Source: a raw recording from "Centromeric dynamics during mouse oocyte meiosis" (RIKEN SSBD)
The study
The collection holds confocal time-lapses of mouse oocytes in meiosis, made to follow SUMO, PIAS ligases, Sgo2 and PP2A at centromeres, and centromeric cohesion.

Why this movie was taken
It is one of several recordings of oocytes expressing Sgo2-SunTag, and was not selected for what it shows. Left panel: Sgo2-SunTag (green; reports where tagged Sgo2 is) and H2B-mCherry (magenta; chromosomes), as a maximum projection of 10 planes 2.5 µm apart. Right panel: transmitted light, middle plane only. 0.085 µm per pixel, field 30 µm; 141 frames about 2.1 min apart, 0 to 293.9 min. The meiotic stage at the first frame is not recorded, and no genotype or treatment is stated. Limits: depth is flattened, so signals at different heights can overlap; the coarse plane spacing can miss small signals; images are smoothed (gamma 0.8) with one fixed contrast per channel, so a weak channel may show mostly background; bleaching is uncorrected; jumps of the whole field are probably microscope re-centring.

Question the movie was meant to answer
Not stated; presumably, where is Sgo2-SunTag relative to the chromosomes, and do its position and brightness change as the oocyte is filmed?

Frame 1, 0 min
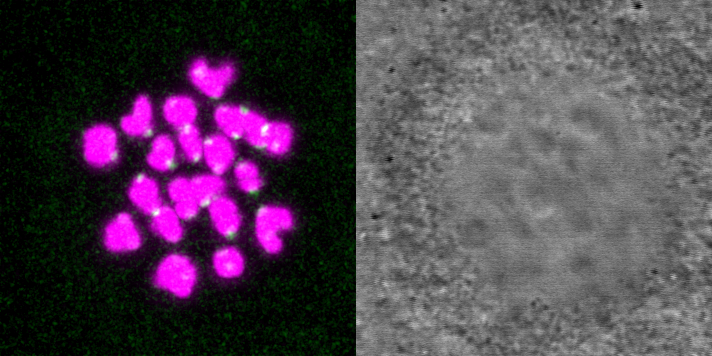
A mouse oocyte in meiosis carries its chromosomes first as 20 bivalents, homologous pairs joined by crossovers and by cohesin along the sister arms. Mouse centromeres lie near chromosome ends, so a bivalent pulled by a spindle has its two centromere pairs at opposite tips. At anaphase I, separase cuts the meiotic cohesin subunit Rec8 on the arms, freeing homologues; in earlier work, Sgo2 recruits PP2A to pericentromeres, keeping Rec8 there dephosphorylated and uncut so that sisters stay together until meiosis II. The recording asks where tagged Sgo2 sits on the chromosomes and whether that changes.

The nuclear envelope has probably already broken down: the chromosomes are fully condensed into roughly 20 compact bodies, and transmitted light shows no nucleolus or sharp nuclear rim, only a smooth zone that excludes granular cytoplasm, as a spindle region does. Sgo2-SunTag is already concentrated in small foci at chromosome tips, with little elsewhere. Several elongated bodies carry a focus at each end, as expected for bivalents with centromeres facing apart. I therefore favour meiosis I, before anaphase. The bodies spread over nearly 20 µm without forming a line, which fits prometaphase or a metaphase plate seen face-on; the flattened projection cannot separate these.

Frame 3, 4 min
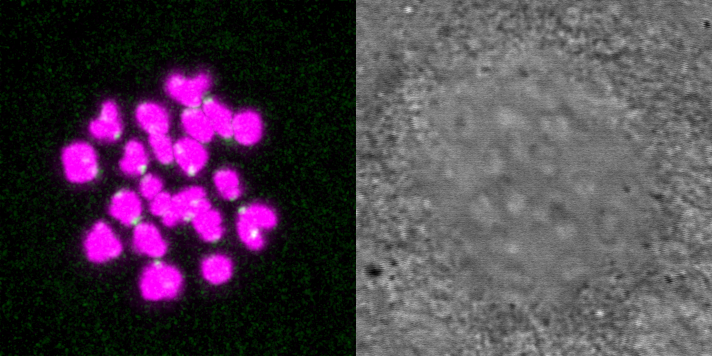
The bivalents are rocking and tilting in place, and no edge-on plate is in view. The set moves together with the smooth zone around it and turns by a few degrees, which could be the oocyte drifting or rolling, so I read no directed transport into it. Within the set, most chromosomes keep their neighbours, while a small body appears beside the central cluster, probably swinging out from above or below another chromosome.

Sgo2-SunTag stays at chromosome tips. Individual foci brighten, fade or shift between frames, most likely because tilting carries centromeres between the widely spaced planes, rather than because Sgo2 is loading and unloading. Where two foci are visible on one body, their axes point in different directions. In a spindle lying flat, bivalents under stable bipolar tension would share one axis, so this fits prometaphase, with kinetochore–microtubule attachments still being made and corrected. It does not exclude a plate seen from near the spindle pole, where each bivalent points almost at the viewer and slight tilts project in any direction. Microtubules are not labelled.

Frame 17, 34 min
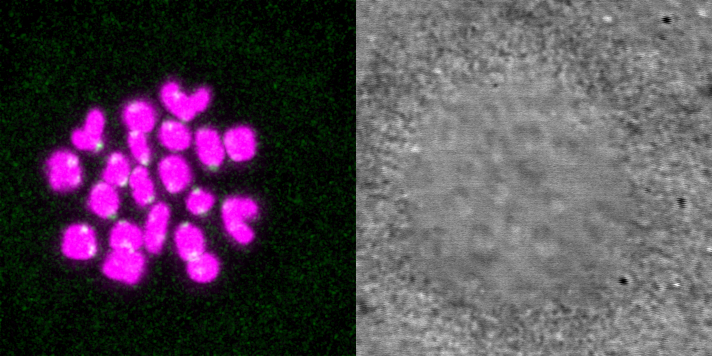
The bivalents jostle in place through this half hour, and no edge-on plate comes into view. Most keep their neighbours while rocking and making short excursions: a small bivalent swings toward the bent chromosome beside it around 19 min, then backs away. One outlying bivalent moves inward until it meets its neighbour by 23 min and stays beside it. The group narrows slightly along one dimension, from about 20 to 17 µm, but tilting could account for this.

As overlapping bodies slide apart, about 20 become distinguishable. Twenty would also fit meiosis II, so the stronger evidence for meiosis I remains the elongated bodies with Sgo2-SunTag at opposite tips. Their axes still differ in projection. Either the chromosomes sit on a microtubule mass with unstable attachments and little sustained bipolar tension, or they form an early plate seen near end-on, in which neighbours would also be kept. The flattened view cannot separate these.

Sgo2-SunTag remains at the tips, with no lasting gain, loss or spread along the arms. Individual foci still come and go, so there is no sign of regulated release.

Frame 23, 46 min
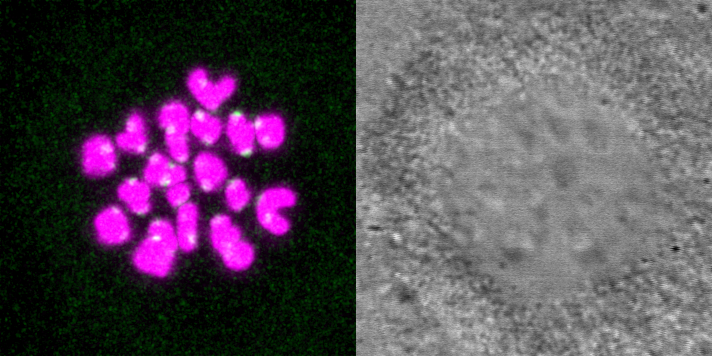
The bivalents remain before anaphase I, in prometaphase or on a loose plate seen near end-on; no edge-on plate appears. The group spans about the same width and height as at 34 min, so the slight narrowing I noted earlier has not continued. Chromosomes and smooth zone shift together, mostly in the last two minutes, which is oocyte drift or re-centring rather than spindle transport.

Within the group, the motion is local and reversible. The small bivalent that earlier approached the bent chromosome now swings the other way, against the large central one, by 38–40 min, then backs off. Such excursions in two directions would fit short-lived microtubule attachments or pushing, though neither is visible. The elongated central body narrows at its waist by 44 min and appears as two small lobes at 46 min, as its neighbour closes in. A tilted or stretched bivalent, or overlap, explains this more readily than homologue separation, because the others remain paired.

Sgo2-SunTag stays at chromosome tips, sometimes as a focus at both ends of one bivalent, with only flicker in brightness. Centromeric Sgo2 is apparently retained while the chromosomes are moved.

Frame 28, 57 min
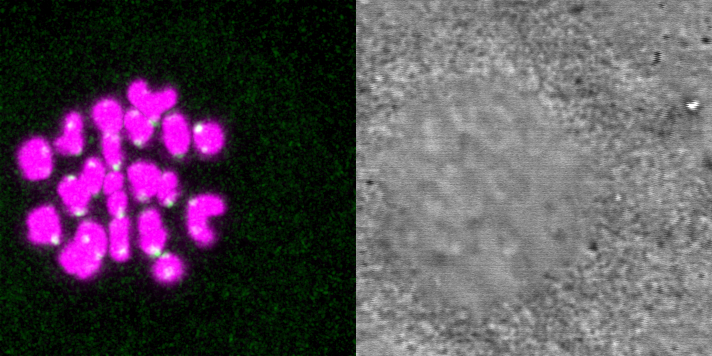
The bivalents are still held before anaphase I: the group keeps its roughly 17–18 µm spread and no edge-on plate appears, while the whole-field shift, largest after 55 min, is drift or re-centring.

Local rearrangements continue. The small bivalent swings against the large central one for a second time and is still touching it at 55 and 57 min. At the edge of the group, an elongated body and a round one slide apart, with a gap opening between 55 and 57 min. This is probably two overlapping bivalents separating, since the elongated one showed Sgo2-SunTag at both ends at 52 min and the other bodies stay paired. The waisted central body now has a focus near each outer end, supporting a tilted or stretched bivalent over separated homologues.

Several slender bivalents now lie nearly parallel, some end to end. That could be early bipolar tension, but rounded and bent neighbours do not share the axis. Sgo2-SunTag stays at the tips, flickering without lasting loss.

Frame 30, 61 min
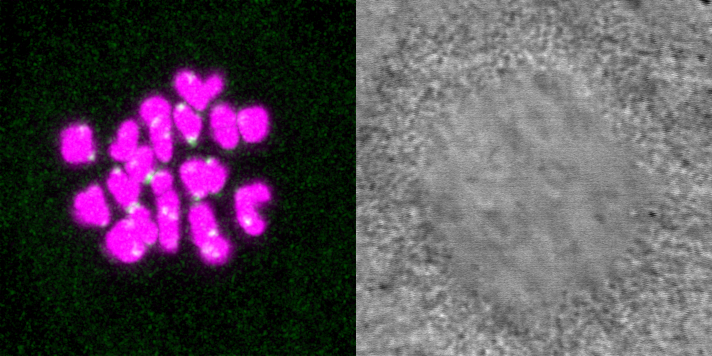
The bivalents are still shifting against one another before anaphase I, and neighbours are now coming together rather than spreading. In about four minutes the round and oval bivalents at one edge, separated by a gap at 57 min, press against each other. Another round bivalent slides onto the elongated one beside it, and the small bivalent, on its longest contact yet, merges in outline with the large central one. The group still spans about 17 µm with no edge-on plate, so these are local contacts or overlaps in projection, not congression.

The end-to-end row I considered as early tension is not holding: its lower members now run together or overlap, which weakens that reading. One small bivalent does show Sgo2-SunTag at both ends, as if stretched, but its neighbours are not aligned with it in projection.

Sgo2-SunTag remains at the tips. Foci on the round and oval pair fade by 61 min while others stay bright, so tilting or a changed focal level is likelier than general Sgo2 release.

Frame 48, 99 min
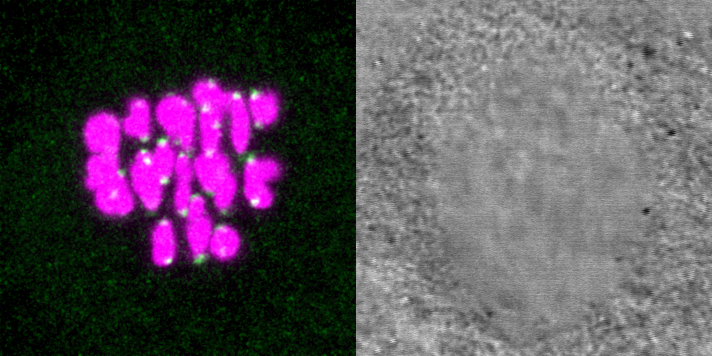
The bivalents are probably bi-oriented or becoming so: many now point along a common axis. From about 80 min, slender bodies across the group tilt the same way, and by 99 min most run nearly parallel. The oval bivalent at the upper edge becomes a thin spindle shape, with Sgo2-SunTag at both tips by 92–99 min. Even the bent bivalent carries foci at opposite ends along this axis. That is what opposing pulls on homologous centromeres would produce while crossovers and arm cohesion still hold the pair.

Two histories would look alike here. Attachments may be maturing on a spindle that lies flat. Alternatively, the spindle may already have held a plate seen near end-on and now be rolling toward the image plane, which turns small scattered tilts into one shared direction and makes rounded bodies look longer. Depth is flattened, so I cannot choose.

The group still spans about 16–17 µm both along and across that axis, which means either that congression lags or that a disc is seen obliquely. A round bivalent detaches from an elongated neighbour by 67 min, then moves back beside it by 92–99 min.

Sgo2-SunTag stays at the tips, without lasting loss, as the bivalents line up.

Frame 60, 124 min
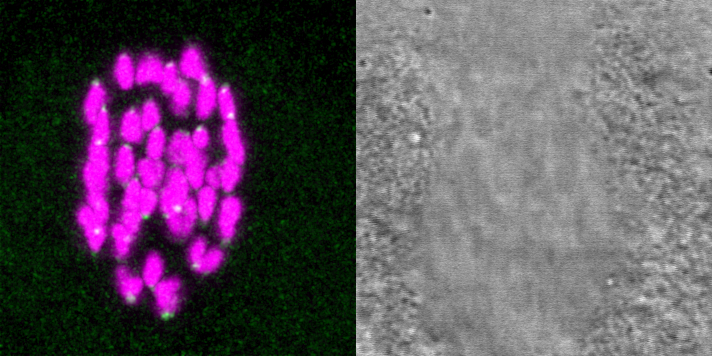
The oocyte has entered anaphase I: arm cohesion has apparently failed on most or all bivalents within about four minutes. From 99 to 120 min the bivalents stay whole, and more run parallel with Sgo2-SunTag at opposite tips, consistent with bi-orientation. Gaps open inside the set at 122 min, and by 124 min the roughly 20 bodies have become nearly twice as many smaller ones, as expected if separase cut arm Rec8 and freed homologues as dyads; some could be single chromatids, which overlap hides. The set lengthens along the shared axis from 16 to 23 µm and narrows to about 14 µm, while the smooth zone becomes a long column, so the spindle is probably elongating.

Dyads of the two sets are still mixed in projection, with many in mid-spindle. They may have started scattered along the axis, or a plate and its two daughter sets may be seen obliquely and overlap.

Sgo2-SunTag is still on the centromeres at 124 min, with about as many and as bright foci as before separation, some at the outermost, leading tips. Arm cohesion therefore fails while the protector is still in place, which is the order that selective protection of pericentromeric Rec8 requires.

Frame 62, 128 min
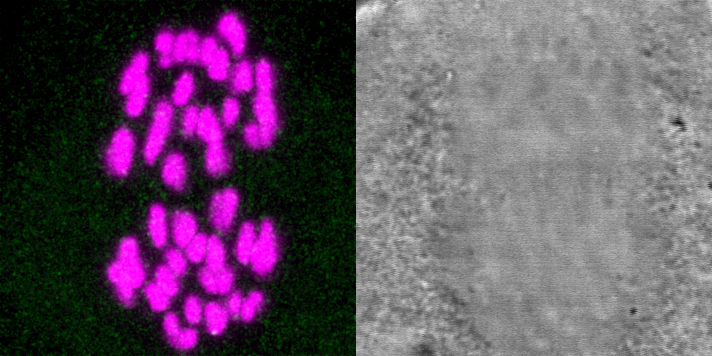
The oocyte is completing homologue separation in anaphase I. Within two minutes the mixed dyads resolve into two sets with a gap between them, and by 128 min the whole array is about 29 µm long, up from 23. Each set looks compatible with about 20 dyads, though overlaps prevent an exact count. No body obviously lags in the gap. Each set still spreads over roughly 14 µm along the axis, so either its dyads have not gathered at a pole or it is a disc seen obliquely; spindle elongation probably contributes to the separation, but the spindle is unlabelled.

Sgo2-SunTag abruptly leaves the centromeres: the foci, still strong at 124 min, are reduced to a few at 126 min and almost none at 128 min, in both sets. Diffuse reporter signal around the chromosomes is unchanged at 126 min, so this is real loss from chromatin rather than bleaching or a shift of focus. Endogenous Sgo2 is likewise displaced from pericentromeres as mouse oocytes leave meiosis I (PMC12436617). Release or degradation as APC/C becomes active and Cdk1 activity falls could cause it. I see no widespread splitting into chromatids, so centromeric cohesion apparently outlasts visible Sgo2, though sisters are not resolved.

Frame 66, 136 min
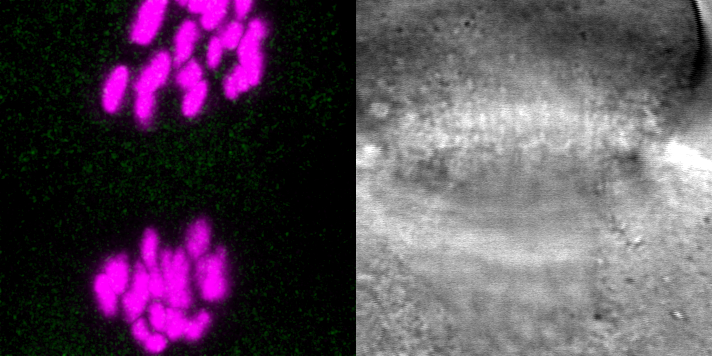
The oocyte is now pulling its separated homologue sets far apart and probably starting first polar body extrusion. At 130 min one trailing dyad of the retained set, the set on the oocyte side, almost touches the outward set. The two have parted by 132 min, and the gap then grows quickly to about 4 µm at 134 min and nearly 8 µm at 136 min. Spindle elongation, possibly helped by cortical outpocketing, would explain this abrupt widening.

The cortex comes into view from 132 min as a dome over the outward set, and by 136 min shoulders flank the region between the sets, as expected where a cleavage furrow will pinch. It has not visibly closed, and only one focal plane is shown.

The retained set gathers from about 14 to 11 µm, both along and across the axis, probably as its dyads move poleward; the other set partly leaves the field, so its gathering cannot be judged.

Sgo2-SunTag foci do not return, which supports real loss. Neither set visibly scatters into chromatids, although overlaps hide individual sisters.

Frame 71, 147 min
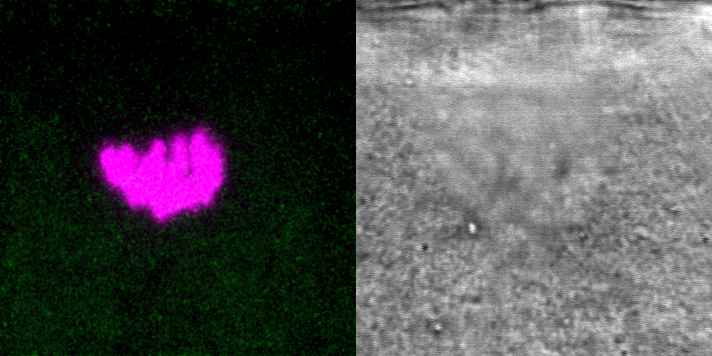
The oocyte is finishing meiosis I: its retained dyads are being gathered while cytokinesis walls off the first polar body. The gap between sets widens steadily from about 8 µm at 136 min to 15 µm at 143 min, presumably through further spindle elongation. A dark, uneven boundary starts between the shoulders at 141 min and becomes a nearly continuous arc by 143 min, so the furrow has closed at least in this plane; whether a midbody bridge remains cannot be seen. The polar body then leaves the field because the view shifts.

The retained set shortens along the spindle axis from about 12 to 8 µm, with less change in width. Its poleward ends fuse in outline into a blunt point while arms trail as parallel fingers, as expected if kinetochores lead toward a narrowing pole. The dyads stay condensed, with no sign of a nucleus.

Sgo2-SunTag remains without foci. Diffuse signal is stronger in the deeper cytoplasm now in view, probably unbound reporter, so this is not evidence of reloading.

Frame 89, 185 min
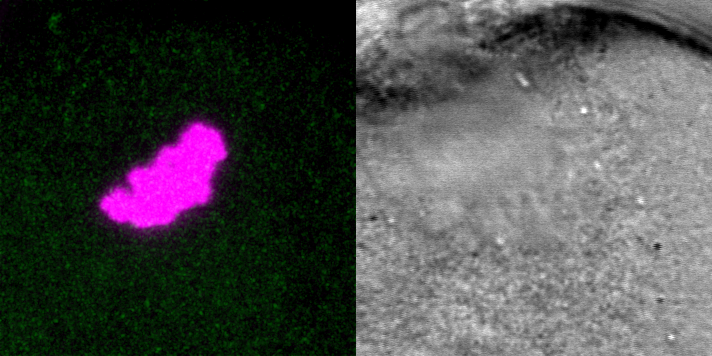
The oocyte is probably passing from telophase I toward meiosis II without rebuilding a nucleus: its retained dyads stay condensed and packed for an hour after homologue separation. They trail arms as a crescent at 153 min and as separate fingers at 160–166 min, but by 185 min most gaps have closed. The mass changes little in size, from about 7.5 to 6.5 µm in its short dimension and from 11 to 12 µm in its long one. This slight flattening could be early gathering by a new spindle, but tilt or telophase packing could also explain it, and no clean metaphase II plate is resolved.

From 166 min the chromosomes and the polar-body boundary turn together, so the oocyte is probably rolling rather than its spindle rotating. The smooth zone still links the chromosomes to that boundary, as expected of spindle remnants or spindle-associated cytoplasm.

Sgo2-SunTag shows no chromosomal foci, hence no detectable centromeric reloading. A faint patch beyond the boundary at 178–185 min lies away from the retained dyads and may be a polar-body aggregate.

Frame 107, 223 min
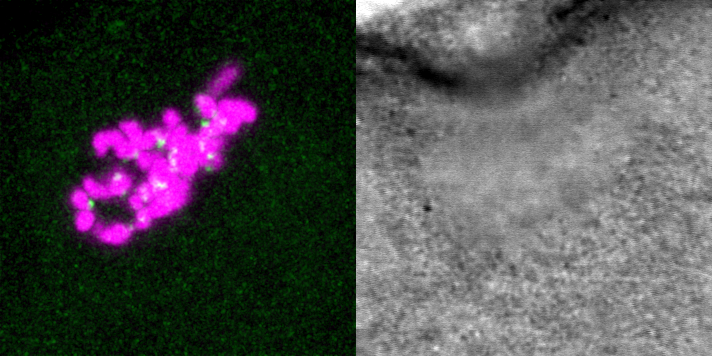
The oocyte is entering prometaphase II: its retained dyads reload Sgo2-SunTag, then come apart from the packed post-anaphase mass. Until about 197 min the mass stays compact, with no clear foci. A possible first focus appears at 204 min, several are clear by 210 min, and more by 216 min, as the first dyads peel from the edge. By 223 min the set has opened into rods and paired lobes around gaps, lengthening from about 12 to 18–20 µm. Rolling may contribute, but would not itself create foci.

Some foci lie where two lobes meet, as expected for pericentromeres still joining sister chromatids. Reloading probably follows rising Cdk1 activity; in other work, Bub1-phosphorylated H2A recruits Sgo2. New microtubules probably spread the dyads, within a broad smooth zone still beneath the polar body.

The flattening I tentatively linked to a new spindle at 185 min now looks more like telophase packing.

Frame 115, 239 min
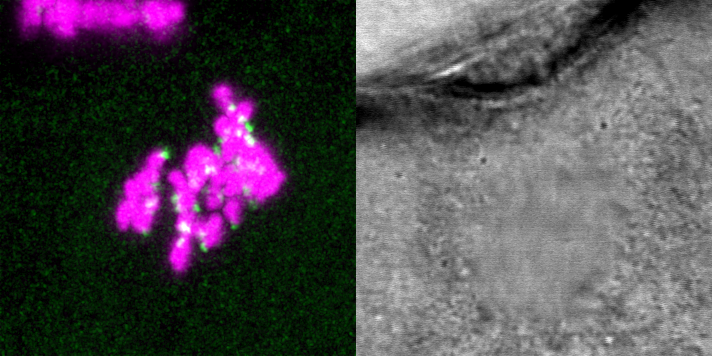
The oocyte is in prometaphase II, and its dyads are being moved individually without yet forming a plate. One dyad on the side away from the polar body drifts off by 225 min and sits 2–3 µm clear of the group at 229–233 min. It reconnects by 237 min and is drawn in by 239 min, shortening the set from about 22 to 16 µm. A Sgo2-SunTag focus marks its inward-facing tip, so the centromere probably leads the return, as in microtubule-driven congression. Meanwhile, dyads on one flank bunch together and detach as a clump by 237 min, so gathering is not uniform.

Sgo2-SunTag foci become more numerous and brighter, many at dyad tips, so centromeric loading is probably continuing; depth and tilt could add to this. The smooth zone also becomes rounder.

A chromosome bar entering from the polar-body side is probably the discarded set, still condensed and without visible Sgo2 foci, though it is only partly in the field.

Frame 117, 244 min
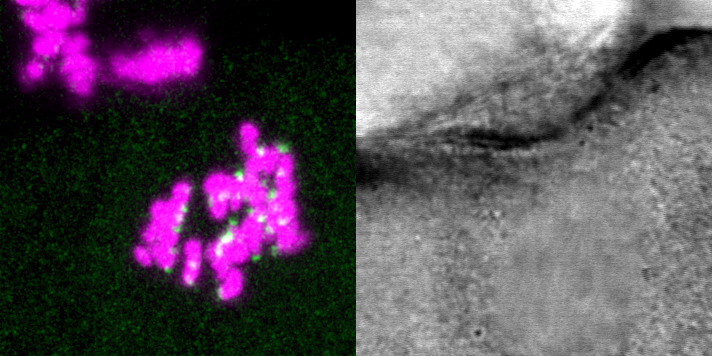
The oocyte is still in prometaphase II, with dyads reshuffled rather than congressing: the set keeps its roughly 15–16 µm extent and no plate forms. The strand of dyads beside the flank clump breaks up at 241 min, and by 244 min one rod stands alone between the clump and the main group. The others draw apart around a chromosome-free space.

Several Sgo2-SunTag foci now lie on chromosome edges facing this space, including a row along the clump's inner side, as if dyads sat side by side with centromeres toward a central microtubule mass. A ring around a forming spindle would look like this, but other foci face outward, so this is tentative. Sgo2-SunTag stays bright with no clear further gain, so loading may be levelling off.

More of the presumed polar-body set is visible, as a bar and a cluster of condensed rods. It carries only a few faint Sgo2 foci, far weaker than the oocyte's. Diffuse signal is also several times lower there, so scarce reporter could explain this as readily as weaker loading.

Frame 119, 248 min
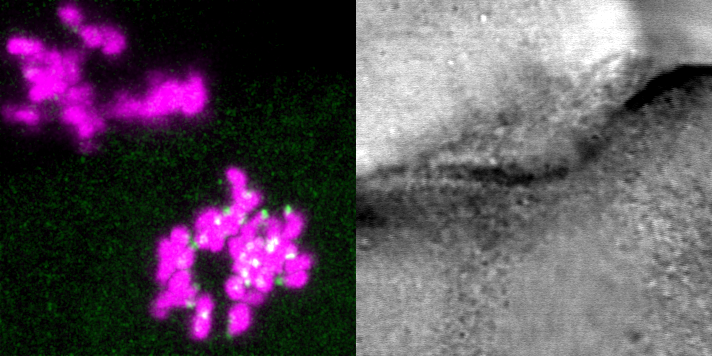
The oocyte remains in prometaphase II, its dyads drawing into a looser ring rather than a plate. The flank clump closes most of the gap to its neighbours and by 248 min touches the dyads nearest the polar body, so the chromosome-free space becomes a smaller, almost enclosed hole of about 3–4 µm. The set narrows only slightly, from about 15 to 14 µm, so this is mostly local gathering, probably by microtubules that are not labelled.

Sgo2-SunTag stays bright, but its arrangement changes. The inner row on the clump persists at 246 min, then mostly fades, and the large focus across the space gives way to many foci lying over the main group. Dyads have probably tilted or rolled, turning centromeres toward the viewer. This weakens my 244 min idea of centromeres facing a central microtubule mass.

The presumed polar-body set shows more separate condensed rods as it enters the field. A few carry a faint Sgo2 focus, so this set has probably kept or regained some centromeric reporter, at a lower level than the oocyte's dyads.

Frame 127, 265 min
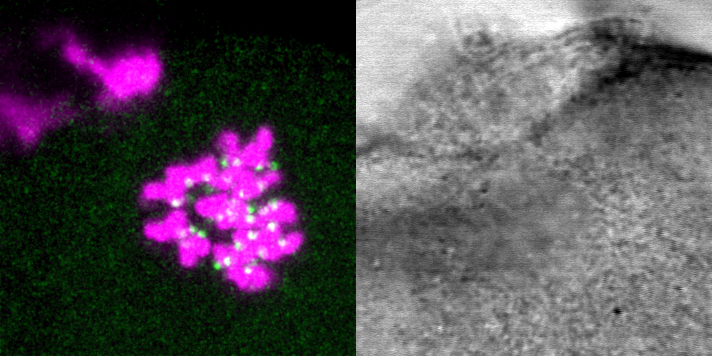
The oocyte is still in prometaphase II, but its dyads are organising into a rosette, with centromeres inward and chromosome arms outward. Sgo2-SunTag foci line the inner side of the flank clump at 250–254 min and of the dyads nearest the polar body at 256–258 min. By 262–265 min arms project around much of the edge, while most foci lie inside. The outlying rod toward the polar body, with its focus on the inward end, rejoins by 262 min. Kinetochores are probably engaging a central microtubule mass while arms are pushed outward, as chromokinesins do in other cells.

This revives my 244 min idea, which I discounted too readily at 248 min. The chromosome-free space breaks into small gaps, yet the set keeps its 14 µm extent, so this is reorganisation rather than congression. The polar-body set and boundary also change, so rolling toward an end-on view may contribute.

Sgo2-SunTag stays bright at centromeres, without clear further loading or loss. Some foci sit in close pairs, possibly sister centromeres, though neighbouring dyads would look similar.

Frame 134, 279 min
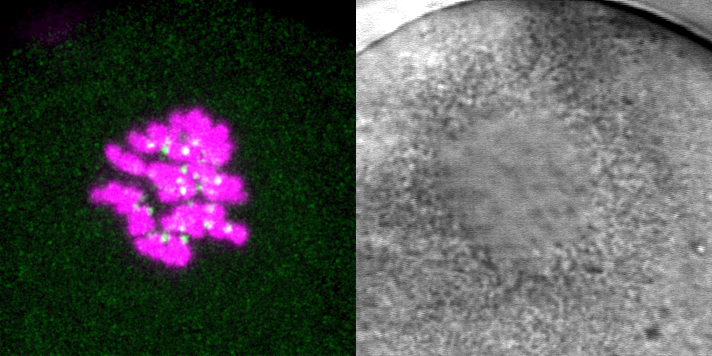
The oocyte is still in prometaphase II. Its dyads keep the rosette, with no edge-on plate visible. Over 14 minutes the set holds at about 13–14 µm in both directions while dyads shift locally: arms extend outward as rods, several nearly parallel by 273–277 min, and the flank clump joins the neighbouring dyads into a curved strand by 275 min. Sgo2-SunTag lies mostly inside the group or on inward-facing edges, including along this strand, so central microtubules probably still hold the kinetochores while arms are pushed out.

The oocyte is also rolling: the polar-body set fades from the imaged depth and a smooth cortex replaces the boundary. The smooth zone now appears as a round disc about 13 µm wide, nearly matching the chromosomes. This could be a spindle seen end-on with a plate forming face-on, or a still-rounded microtubule mass; the projection cannot decide.

Sgo2-SunTag foci flicker, with no lasting change in centromeric signal.

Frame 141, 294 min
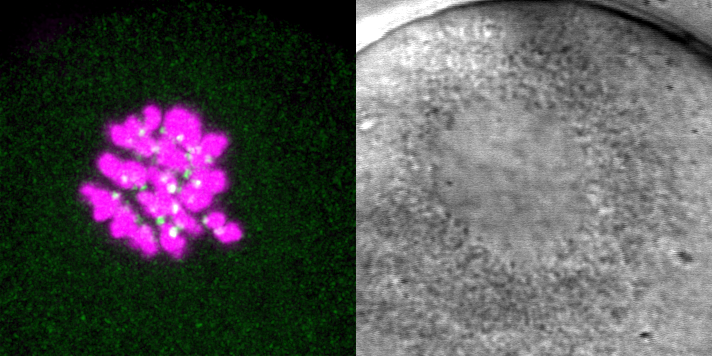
The oocyte ends the recording still in prometaphase II, or with a plate forming face-on; its dyads keep the rosette, about 13 µm across, over a smooth disc of similar width. The curved strand on the flank stays apart from the main group, with Sgo2-SunTag along its inner edge from 281 to 294 min. A neighbouring oval dyad stands clear at 281–286 min, then meets the group by 290 min. On the opposite side, a two-lobed body nearly detaches by 294 min, with a focus at its inward end. Central microtubules therefore probably still hold centromeres inward, while individual dyads move in and out.

Sgo2-SunTag foci seem sparser at 290 min and abundant at 292 min, which fits tilt and depth better than turnover. No anaphase II begins and no dyads visibly scatter into chromatids. Across the movie, centromeric Sgo2 was lost around anaphase I and reloaded for meiosis II; its later persistence fits, but does not prove, protection of sister cohesion.

